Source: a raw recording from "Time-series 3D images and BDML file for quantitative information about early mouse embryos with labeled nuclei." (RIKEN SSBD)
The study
Fifteen living ICR mouse embryos with fluorescent histone H2B were imaged in 3D every 10 min for about 3.5 days from the pronuclear stage, to develop a method for segmenting nuclei. Eleven carry H2B-mRFP1; four, imaged under different conditions, carry H2B-mCherry.

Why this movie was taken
It is one of the eleven H2B-mRFP1 recordings, not chosen for any particular event. It shows one embryo (Jcl:MCH(ICR)) in culture, with no treatment or stimulus recorded. Grey is H2B-mRFP1, marking chromatin (nuclei, mitotic chromosomes, polar-body chromatin); cell outlines are unlabelled. Single panel, confocal, 20x oil lens. Only every 50th time point is in the files: 11 frames, 8 h 20 min apart, from 0 h to 83 h 20 min after imaging began (times inferred from file numbers; time since fertilisation unknown). Whole divisions can fall between frames, and single nuclei cannot be reliably followed. Each frame is a maximum projection of 51 planes 1.75 µm apart, so nuclei at different depths can overlap. Lightly smoothed, enlarged 4x to 0.2 µm per pixel; field 98 x 96 µm. Fixed contrast (gamma 0.55, brightest spots clipped), no bleaching or drift correction.

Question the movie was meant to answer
How do the number, size, shape, brightness and arrangement of labelled nuclei compare from frame to frame in this embryo, and how separable are they for segmentation?

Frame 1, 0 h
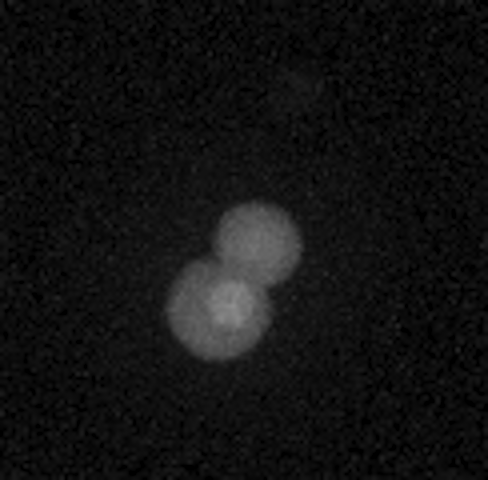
This is a mouse zygote, a single cell whose egg and sperm genomes still sit in separate pronuclei. H2B-mRFP1 is built into nucleosomes, so it shows the chromatin while the cytoplasm and cell boundary stay dark. In mouse embryos generally, the two pronuclei swell, replicate their DNA and move together without fusing; their envelopes then break down and the parental chromosomes meet at the first mitosis. Slow cleavage divisions follow without growth of the embryo, so nuclei become more numerous and smaller up to the blastocyst. The recording follows one untreated embryo, asking how nuclear number, size and spacing change and how separable the nuclei remain.

Here the zygote is in interphase: two round, smooth-edged pronuclei, roughly 17 and 21 µm across, carry diffuse label with no condensed chromosomes. Their large size and apparent contact suggest that they are well expanded and near each other, although they could lie at different depths. The larger is probably paternal, as is usual in mouse, but the label cannot prove parentage. A body about 9 µm wide, roughly twice as bright as the larger pronucleus it overlies, could be second polar-body chromatin at another depth or denser chromatin within the pronucleus; this projection cannot decide. A barely detectable patch farther away could be a polar body, perhaps a degenerating first one.

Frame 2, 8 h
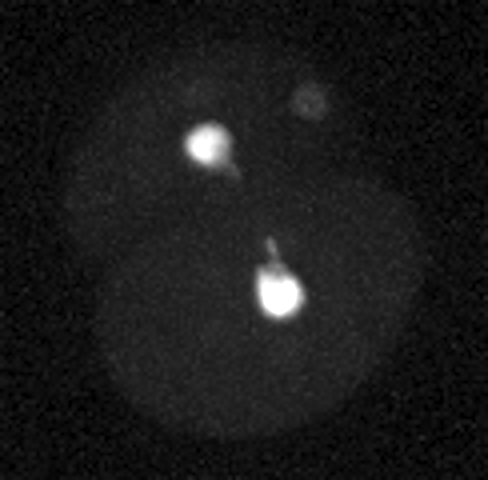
The zygote has completed its first chromosome segregation and is now a two-cell embryo just leaving mitosis. Both pronuclei are gone, replaced by two compact chromatin masses about 9–10 µm wide and 33 µm apart. Faint label in the cytoplasm outlines two overlapping lobes, one per mass, so cleavage is well advanced or finished. The dense, still small masses fit telophase or very early interphase, before the nuclei re-expand.

Each mass trails a thin chromatin tail roughly toward its sister. These are probably the ends of a stretched or broken anaphase bridge, or lagging chromosomes, and could leave unequal genomes or micronuclei. Compaction explains part of the brightening, but the total projected signal has also risen at least 1.7-fold, so H2B-mRFP1 has probably accumulated. The cytoplasmic haze fits free histone released when the pronuclear envelopes broke down and not yet re-imported.

The faint patch seen earlier is now a clear round body about 8 µm wide, in nearly the same place and several times brighter. It is more likely polar-body chromatin than a degenerating remnant; in comparable embryos, polar bodies also make the label from injected mRNA (PMC7575569). Nothing as bright as the spot over the pronucleus remains apart from the two masses, so that spot was either pronuclear chromatin or now lies hidden by one of them.

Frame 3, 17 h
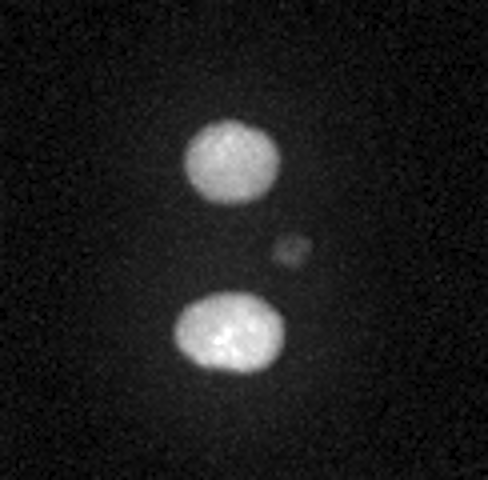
The embryo is still at the two-cell stage, and both daughter nuclei are now in interphase. Their dense telophase chromatin has decondensed into two smooth-edged nuclei, roughly 19 × 17 and 22 × 16 µm, dim compared with the compact masses because the histones are spread through a larger volume. The cytoplasmic haze has faded, probably as free H2B-mRFP1 was imported and incorporated into chromatin. Two-cell mouse embryos usually spend most of a long cycle in G2, when major genome activation occurs; these nuclei fit that period, but H2B does not report transcription or cell-cycle phase.

The lower nucleus is brighter, with several dense spots, perhaps clustered heterochromatin or early condensation; depth could add to the difference. The chromatin tails are gone, probably drawn into the nuclei. The faint 8 µm body, now between the nuclei, matches the earlier polar-body candidate in size and probably shifted as the embryo rotated, though a micronucleus cannot be excluded.

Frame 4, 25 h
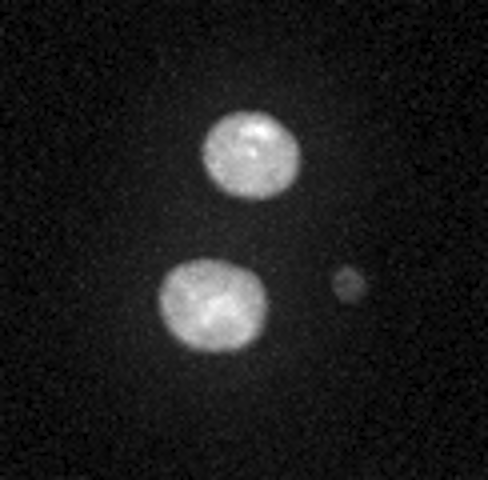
The embryo is still in its long two-cell interphase, about 17 h after we saw it leaving the first mitosis. Both nuclei keep smooth edges and diffuse H2B-mRFP1, with no condensed chromosomes. A second cell cycle of roughly 20 h is normal in mouse, so this is not evidence of arrest; the nuclei are probably in G2, though H2B cannot show that.

Both nuclei have swollen slightly: the lower is about 22 × 19 µm, the upper about 20 × 17.5 µm, and each covers roughly 10% more area than at 17 h. Matching increases favour real nuclear growth, although rotation could contribute. The two now have similar average brightness. The lower nucleus keeps bright central foci of about the same contrast, and 8 h without progress toward chromosomes makes the early condensation I considered at 17 h unlikely. A bright patch now marks the upper nucleus: probably clustered heterochromatin, or chromatin at another depth.

The faint 8 µm body now lies well outside both nuclei, to one side of the pair. This favours polar-body chromatin shifting as the embryo turns, without excluding a micronucleus. All three bodies remain clearly separable.

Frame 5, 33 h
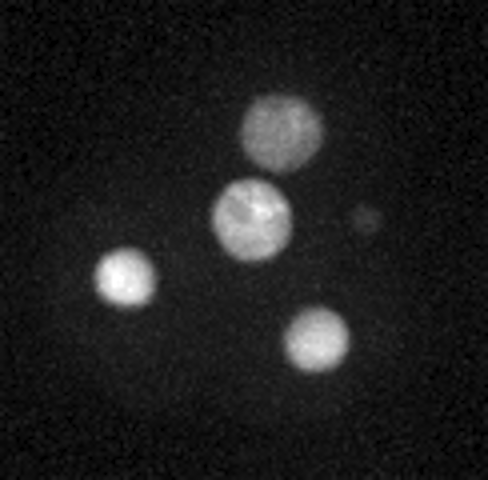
Both blastomeres have completed their second cleavage, and the embryo now has four nuclei, all round, smooth-edged and back in interphase. The divisions happened unseen, between about 17 and 25 h after the first mitosis, which confirms that the long two-cell interphase was not an arrest.

The nuclei fall into two size classes: two about 16 µm across and two brighter ones of 12–13 µm. The smaller pair are probably sisters from the blastomere that divided later, still re-expanding with H2B-mRFP1 concentrated in about half the volume. Such asynchrony is common in mouse embryos, though lineage cannot be traced here. One large nucleus is much dimmer than the other, perhaps because it lies deeper. The other large nucleus has a dark region bordered by dense chromatin, probably a nucleolus or nucleolar precursor with perinucleolar heterochromatin.

No chromatin bridges or obvious new micronuclei are visible. The candidate polar body has faded to a faint patch about 6 µm wide, through degeneration or depth. All four nuclei are separable, although the large pair nearly touch in projection.

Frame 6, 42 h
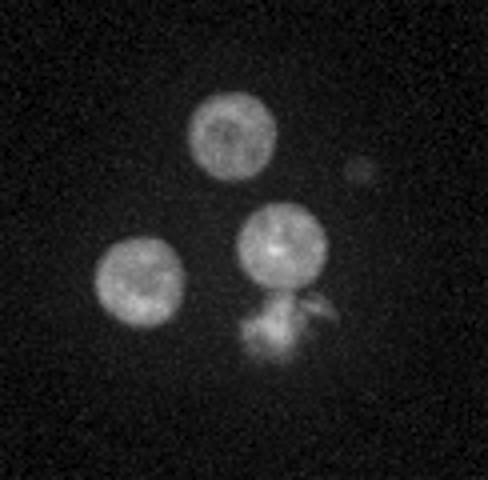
The four-cell embryo is starting its third cleavage out of step: one blastomere has entered mitosis while the other three remain in interphase. In place of its round nucleus is a ragged chromatin mass about 12 µm across with a dense core and projecting arms, which fits prometaphase chromosomes still gathering on a spindle. A separate strip beside it probably contains chromosomes that have not yet congressed. If they fail to join, the daughters could be aneuploid, but one frame cannot show that, and a degenerating nucleus remains possible.

The other three nuclei have all reached about 18 µm, so at least one of the small pair has roughly tripled in volume. Its dimming fits H2B-mRFP1 spreading through a larger nucleus and supports my reading that the small nuclei were recently divided. The mitotic cell may come from the earlier-dividing pair, but lineage is unresolved.

The polar-body candidate stays faint. The mitotic chromatin abuts a neighbouring nucleus in projection, making it hardest to segment.

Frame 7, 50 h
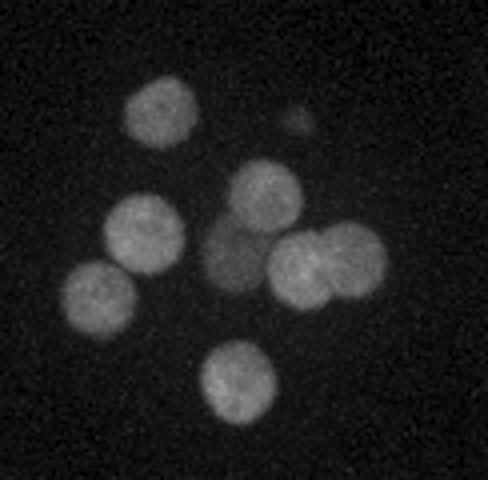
The embryo has completed its third cleavage and reached the eight-cell stage: eight smooth-edged nuclei are visible, all in interphase. Doubling from four means that each blastomere most likely divided once, so the three that lagged at 42 h followed within about 8 h. The eight nuclei also argue that the ragged chromatin was a true mitosis, not a dying nucleus. No stray fragment or obvious micronucleus remains, so the outlying strip probably congressed, although aneuploidy would be invisible here.

The nuclei are now about 14.5–16 µm across, against 18 µm before, as expected when cleavage partitions the embryo without growth. Their similar sizes suggest that all have largely re-expanded. One is much dimmer, probably because it lies deeper, though lower H2B-mRFP1 content is possible.

Compaction usually begins at this stage in mouse, but unlabelled membranes leave it untested. The polar-body candidate persists, faint and about 6 µm wide. Two overlapping groups now make segmentation harder in projection.

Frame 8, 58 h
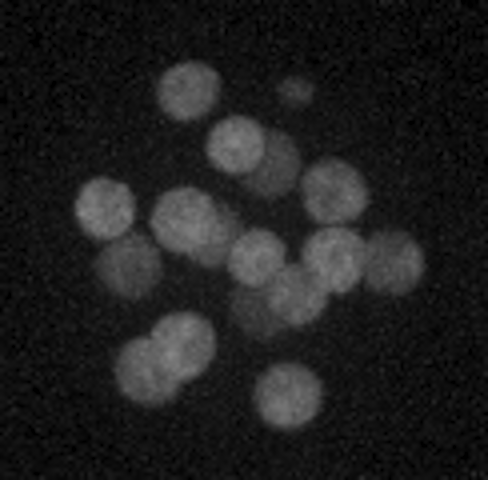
The embryo has completed its fourth cleavage: all eight blastomeres have probably divided, because I count 16 smooth-edged interphase nuclei. The divisions fell between frames, and the exact doubling argues against a lagging or arrested cell. No mitotic figures or obvious fragments are visible.

The nuclei have shrunk from about 15 to 11.5–13.5 µm, roughly half the volume each, while their overall spread has barely changed. This fits nuclei scaling with smaller cells as the embryo cleaves without growing. Division also halves the H2B-mRFP1 in each nucleus, so equal shrinkage should leave brightness about level; many are slightly dimmer, which suggests some further loss through bleaching or waning supply of the label, or a weaker signal from smaller nuclei.

In mouse, this round usually produces the first inside cells, biased toward the inner cell mass. The centrally projected nuclei could be inner, or outer cells above or below; depth and cell outlines are missing. The five dimmest probably lie deeper.

The polar-body candidate persists without dividing, making an independent remnant more likely. Overlap now affects most nuclei, so separation needs the 3D stack.

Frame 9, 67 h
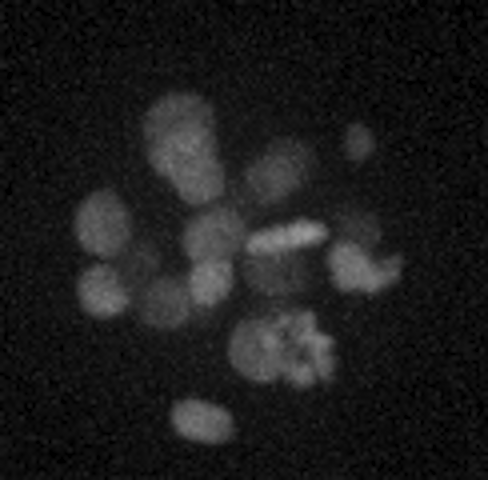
The embryo is entering its fifth cleavage out of step: at least two, probably three, cells are in mitosis while most stay in interphase. One has packed its chromosomes into a dense, straight bar about 16 × 5 µm, a metaphase plate seen edge-on. Another has a lumpy chromatin ring about 14 µm across with a dark centre, which fits prometaphase chromosomes around a forming spindle or a plate seen face-on. A third, compact with a projecting arm, is probably mitotic, though a dying nucleus is possible.

I count about 16 or 17 chromatin masses beside the polar-body candidate, so most cells have not yet divided. Two smaller, brighter nuclei of 9–11 µm might be recent daughters, but overlap leaves this unresolved.

Several interphase nuclei, nearly round at 58 h, are now oval, notably one at the edge. Outer cells may be flattening toward trophectoderm, but viewing angle or a late division stage could explain it, and no cavity is evident. The ring and its neighbouring nucleus merge in projection.

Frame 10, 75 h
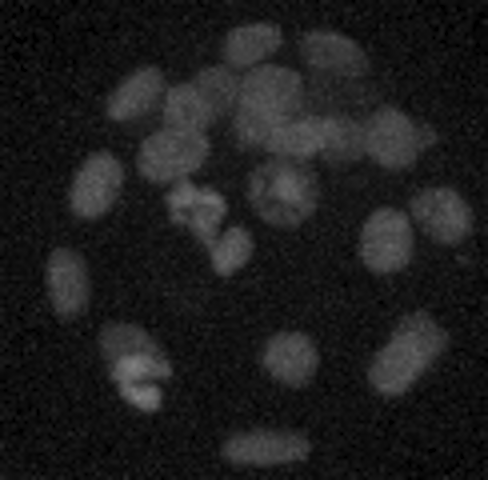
The embryo has probably begun to form a blastocyst: its nuclei now ring a broad empty region, and their overall spread has grown from about 66 × 71 to 86 × 89 µm. Cleavage alone would not widen it. In mouse generally, trophectoderm pumps ions inward, water follows, and tight junctions hold the fluid in a blastocoel. H2B shows only the nuclear displacement, not the cavity.

Many peripheral nuclei are elongated along the embryo's edge, one about 17 × 7 µm, which strengthens the trophectoderm reading from 67 h. Nuclei crowd one side of the embryo, a candidate inner cell mass, although overlying trophectoderm could contribute.

I count roughly 24–26 chromatin masses, so several more cells have divided but the fifth round is probably incomplete. Two dense masses separated by a cleft may be an anaphase–telophase pair; two others share a thin strand, perhaps a bridge. Fragmenting, dying nuclei are alternatives for both. The polar-body candidate is no longer identifiable with confidence. Edge nuclei are mostly separable; the crowded group is not.

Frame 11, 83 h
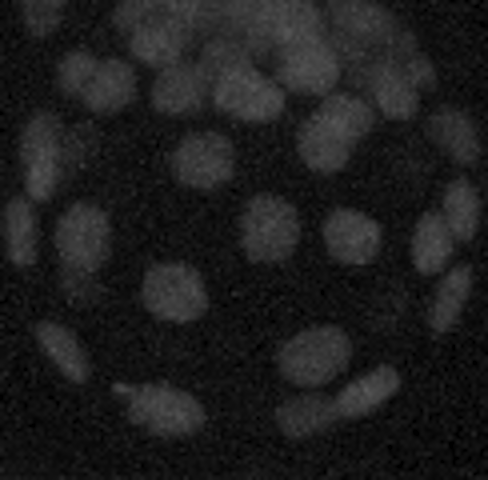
The embryo has probably expanded into a fuller blastocyst. Its nuclei now span about 95 µm across, up from 86 µm, and the crowded side runs out of the field. Nuclei remain sparse across the rest, which fits continued fluid pumping by trophectoderm stretching the wall, though the cavity itself is unlabelled.

Edge nuclei are only about 6–7 µm thick and 13–14 µm long, whereas those over the presumed cavity look nearly round, about 12 µm across. Both views fit flattened, disc-like trophectoderm nuclei, seen edge-on or face-on. The crowded cluster remains the candidate inner cell mass, mixed with overlying trophectoderm.

I count roughly 33–38 nuclei, a minimum given the cropping and overlap, so the fifth cleavage is probably complete. No clear mitotic figure remains, and the dense pairs from 75 h are gone without obvious debris, which favours division over death. One edge nucleus carries a small bright protrusion, perhaps a bleb, micronucleus or overlapping fragment. Nuclei are generally dimmer, through H2B-mRFP1 dilution, bleaching or depth; sparse wall nuclei separate well, while the cluster does not.

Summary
The embryo partitions one large cell through cleavage, then probably uses its outer cells to build a fluid-filled blastocyst. H2B-mRFP1 follows the chromatin throughout. At 0 h, two interphase pronuclei lay close together. By 8 h, the first mitosis had produced two compact daughter masses, which decondensed by 17 h and stayed in interphase at 25 h, swelling slightly. Four nuclei were present by 33 h, one cell was in mitosis at 42 h, and there were eight nuclei by 50 h and about 16 by 58 h. Nuclei shrank as cells divided without growth. A further, unsynchronised round was under way at 67 h, with a metaphase plate and a chromosome ring.

At 75 h, nuclei surrounded an empty region and the embryo had widened. By 83 h it held at least about 33–38 nuclei. Flattened edge nuclei and a crowded pole suggest trophectoderm and a candidate inner cell mass. Cavity, cell fate and cell outlines are unlabelled, so those readings rest on nuclear arrangement.

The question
Partly answered. Number rose from two pronuclei to 2, 4, 8, about 16 and then 33–38 nuclei; counts are secure to 50 h and approximate from 67 h. Four-cell nuclei grew to about 18 µm by 42 h; nuclei then shrank to 14.5–16 µm at 50 h and 11.5–13.5 µm at 58 h. They stayed round or gently oval until 58 h; more elongated ovals appeared at 67 h and flattened nuclei at 75–83 h. Apart from the clipped compact masses at 8 h, brightness rose to 17 h and held at 25 h; the total projected signal then fell to about half by 75 h, although depth, overlap and bleaching confound it. Nuclei separate well from 8 to 42 h, except where mitotic chromatin touches a neighbour; the pronuclei already merge in projection at 0 h, overlap worsens from 50 h, and the 83 h cluster is inseparable in projection. Full segmentation needs the 3D stack.

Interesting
1. Chromatin tails at 8 h and an outlying strip at 42 h could mean segregation errors tolerated by an embryo that still probably cavitated. Other mouse embryos with such errors can reach the blastocyst, and those forming no micronuclei at the first mitosis were euploid when sequenced at the two-cell stage (PMC6972754). I am moderately sure of the structures but unsure of aneuploidy, since late congression or projection could explain the strip. The 10-min stacks, kinetochore labelling and single-cell sequencing would test this.

2. Cells drifted out of step: nuclei formed two size classes at 33 h, one of four cells was in mitosis at 42 h, and mitosis and interphase coexisted at 67 h. The asynchrony is clear; whether early dividers differ in fate is a guess. Tracking lineages to CDX2 and NANOG staining would test it.

3. Oval nuclei appeared at 67 h, before a cavity was evident, so outer cells may begin flattening before fluid stretches them. I have low confidence, because viewing angle or division stage could explain this. Membrane labelling, 3D nuclear shape and blocking Na⁺/K⁺-ATPase with ouabain, which reduces lumen volume in mouse blastocysts (PMC6912163), could separate early flattening from cavity pressure.

